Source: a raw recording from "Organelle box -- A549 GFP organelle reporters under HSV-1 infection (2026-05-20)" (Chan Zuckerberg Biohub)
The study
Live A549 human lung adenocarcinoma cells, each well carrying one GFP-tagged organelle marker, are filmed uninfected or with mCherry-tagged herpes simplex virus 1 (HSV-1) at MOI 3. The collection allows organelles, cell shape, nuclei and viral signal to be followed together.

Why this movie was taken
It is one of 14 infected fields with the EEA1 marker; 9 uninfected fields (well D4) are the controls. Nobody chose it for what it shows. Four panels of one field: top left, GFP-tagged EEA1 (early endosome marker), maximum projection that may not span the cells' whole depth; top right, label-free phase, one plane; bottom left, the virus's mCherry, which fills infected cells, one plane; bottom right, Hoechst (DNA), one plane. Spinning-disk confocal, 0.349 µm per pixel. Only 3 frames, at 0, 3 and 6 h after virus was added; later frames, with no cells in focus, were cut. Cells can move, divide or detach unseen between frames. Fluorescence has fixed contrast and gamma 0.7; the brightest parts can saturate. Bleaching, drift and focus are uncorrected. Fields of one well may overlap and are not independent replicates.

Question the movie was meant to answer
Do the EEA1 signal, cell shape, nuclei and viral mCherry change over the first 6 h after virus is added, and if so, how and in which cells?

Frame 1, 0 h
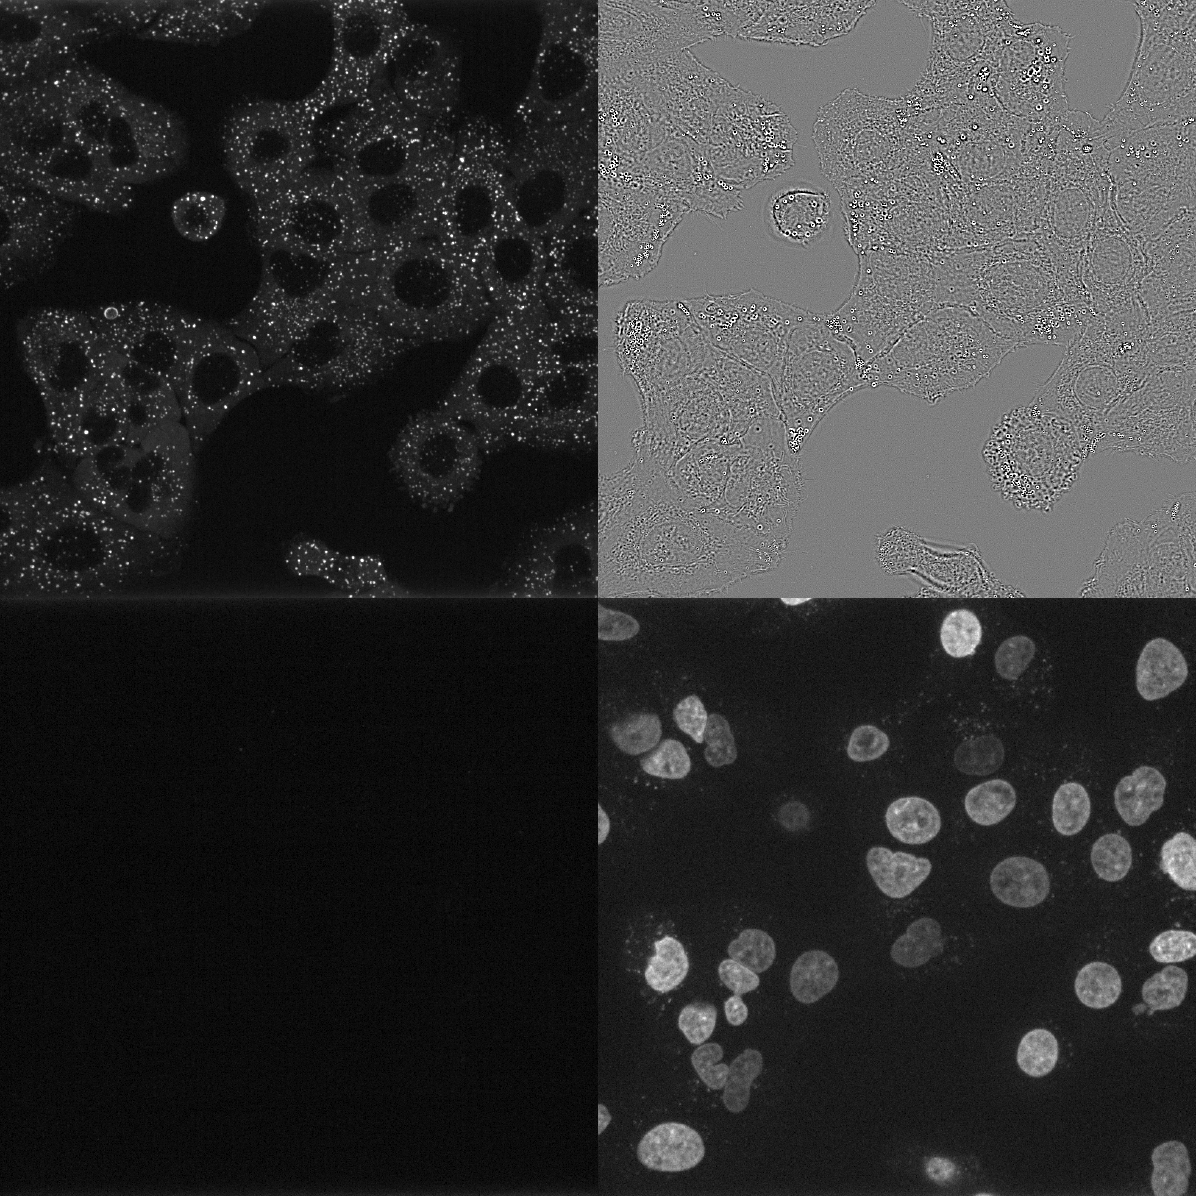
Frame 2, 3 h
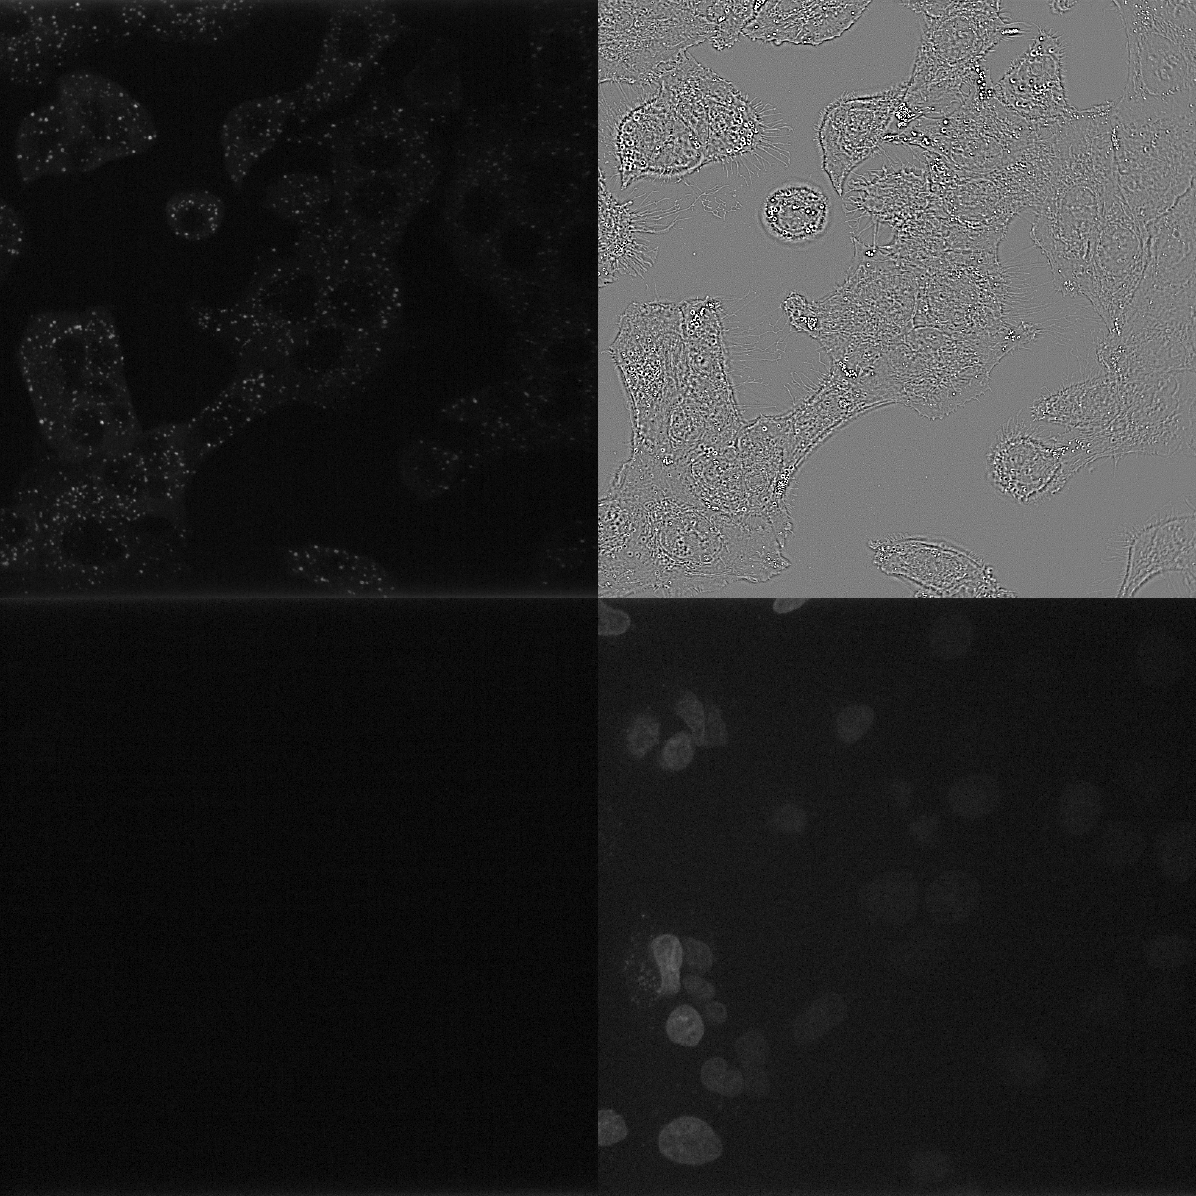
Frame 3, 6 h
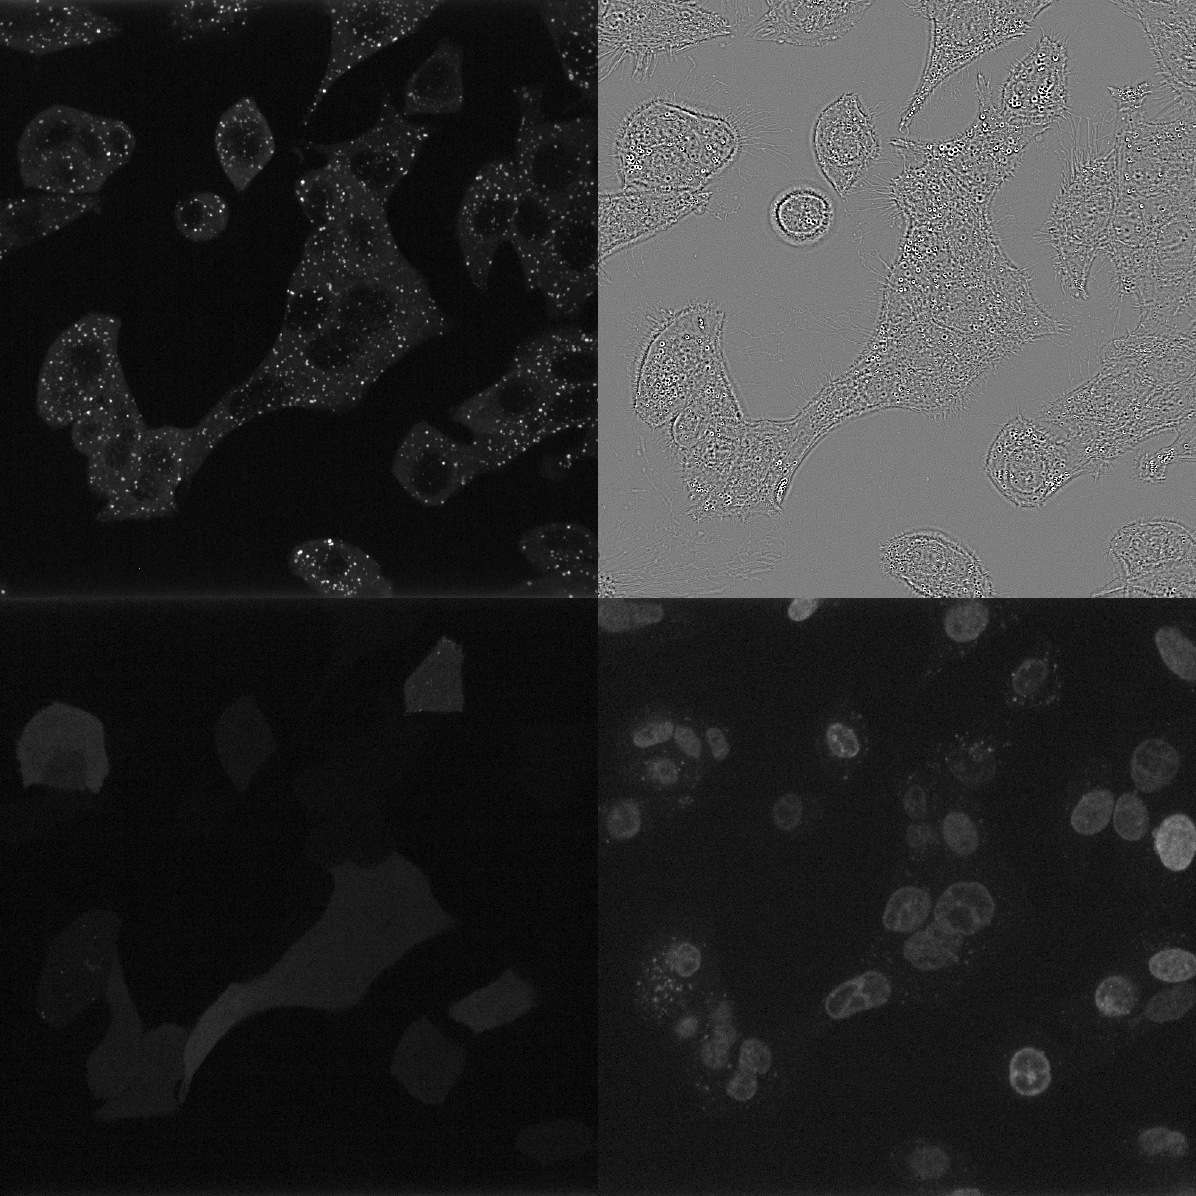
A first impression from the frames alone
Cells retract before the viral reporter is clear, including cells still dark at 6 h. Frames: by 3 h cell margins have withdrawn from substrate held at 0 h, leaving fibres, and no cell has clear mCherry. By 6 h the islands have split, and a right-hand cell without visible mCherry also trails fibres. The background notes say uninfected fields spread instead over this time. Established knowledge: HSV-1 rounding is usually described later than 3 h. Inference: entry signalling, immediate-early proteins, a soluble factor in the inoculum, paracrine signals from infected neighbours, or handling could trigger contraction without detectable reporter. The 3 h fluorescence is out of focus, so reporter onset in each cell is uncertain. There is one well per condition.

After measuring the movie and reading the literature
Infected cells shrink before virus reporter glows
Some lung cells given herpes simplex virus pulled in their edges within three hours, before its red reporter could be detected; all five such cells followed in a sharply focused field glowed by six hours, so they were probably already infected.

What cannot be tested comes first: there is no mock or inactivated inoculum, one well per condition and 3 h sampling. So the cause of the retraction, and the viral step behind it, are inferred.

The retraction is real. In the main movie, sharp in phase throughout, cells have withdrawn by 3 h, leaving fibres on ground covered at 0 h; by 6 h the islands have split. Coverage falls 72, 68, 56%. It rises in 3 of 3 uninfected fields, where no more than 1.1% of the field is vacated per interval. Two of 2 other infected fields show retraction by eye at 3 h. Their area measure is defocus-biased before 3 h and does not show loss there; it drops clearly at 3-6 h. A few control cells that round up, apparently in mitosis, also have short fringes.

Does it come before the reporter? The main movie cannot say, since its 3 h fluorescence is defocused. Two fields are in focus at 3 h. Of 11 clearly retracted cells, chosen by hand and unblinded, 5 have no detectable mCherry, 2 are borderline and 4 are already positive. The claim therefore holds for 5 of 11, all from one field, and means 'below detection in one plane'.

Were those dark cells infected? All 5 of 5 are positive by 6 h. In the main movie, 5 of 5 cells retracted at 3 h are also positive at 6 h. At 6 h most cells that look black there are weakly positive: 81% of nuclei exceed threshold. One right-hand cell is truly dark and fringed, with ordinary-looking chromatin; its fate is unknown.

Several measurements speak against a tight link. Phase texture at 3 h did not significantly predict 6 h mCherry in any of the 3 fields. Among unselected nuclei in C_4_15, dark ones turned positive within 3 h in 7 of 19, 6 of 8 and 2 of 6 cases. With 94% positive by 15 h, eventual positivity is nearly universal and cannot prove that infection caused the earlier retraction.

The best reading is ordinary early cytopathic contraction in infected cells whose reporter lags. mCherry onset is known to vary by over 3 h between cells. The nearest paper opened, PMC7948757, places the first shape and stress-fibre changes at the stage when ICP0 leaves the nucleus, before late rounding, at the same MOI. The record reports no result. What remains new is small: in A549, edge retraction seen without label can come before this mCherry becomes detectable. Maximum projection plays no part, because phase and mCherry are single planes.

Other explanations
1. Inoculum material, handling or well effect (about 10%). FOR: one well per condition, no mock-inoculum information. AGAINST: loss continues for hours, and adjacent cells differ. The needed test (mock or inactivated inoculum) cannot be run here.
2. Entry or tegument signalling before viral gene expression (about 6% as main cause). FOR: 5 of 11 retracted before detectable mCherry. AGAINST: 3 h allows immediate-early expression; undetected mCherry is not absence of viral genes. Not separable here.
3. Contraction of uninfected neighbours, paracrine or mechanical (about 4%). FOR: one dark retracted cell at 6 h with ordinary-looking chromatin beside a gap. AGAINST: 5 of 5 dark retracted cells followed in C_4_15 became positive; no cell can be shown to be uninfected.
4. Artefact. The GFP maximum projection is not used: phase and mCherry are single planes. A focus change can alter phase texture and did bias coverage at 0 h in C_4_13 and C_4_15; it cannot produce fibres on formerly covered ground in the main movie, whose phase is sharp throughout. Single-plane mCherry could miss signal off-plane, and gamma plus black-point clipping could hide weak signal, so 'undetectable' is a limit, not zero. Three-hour sampling cannot order events within an interval.

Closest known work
PMC7948757 (opened in passages), nearest: eYFP-ICP0/gC-mCherry HSV-1 in HFF at MOI 3, 3.5-9.5 h. Same: infection is asynchronous, about 95% infected predicted at MOI 3, ICP0 signal at 2-3 h, shape change 'seem to be initiated during stage 2' and rounding in stages 3-4. Differs: HFF, actin stain, no live edges. Left as new: only that in A549 label-free edge retraction can come before this reporter's detection.
PMC5671993 (opened in passages): mCherry onset varies by over 3 h between Vero cells. Same: explains dark infected cells. Differs: no morphology in passages read.
PMC6249643 (opened in passages): label-free imaging; HeLa cells shrink with vaccinia, first peak about 100 min; HSV-1 index change late. Differs in virus and readout.
PMC13431605 (opened in passages): HSV-1 F-actin up at 6 h, down at 12-24 h, US3-dependent. No edge retraction.
PMC2882321 (opened in passages): ICP0 nuclear at 3 h, cytoplasmic later; title reports microtubule dismantling. Candidate effector only.
PMC5086611, PMC7694389 (search abstracts only): alphaherpesvirus US3 and cytoskeleton.

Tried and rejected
Coverage at 0-3 h in C_4_13 and C_4_15 (defocus bias). Phase texture as a retraction score: no significant link to later mCherry in 3 of 3 fields. Hoechst registration for drift: implausible 179,112 px in the main movie at 3-6 h, where landmarks stay put. Nuclear segmentation at 3 h in the main movie: only 23 nuclei. Chromatin pattern as an infection marker: n = 1, suggestive. C_4_13 tracking to 6 h: the large upper-right cell was not followed and the identity of the cell beside the round one (0.94 to 4.08) is uncertain, so neither is counted.

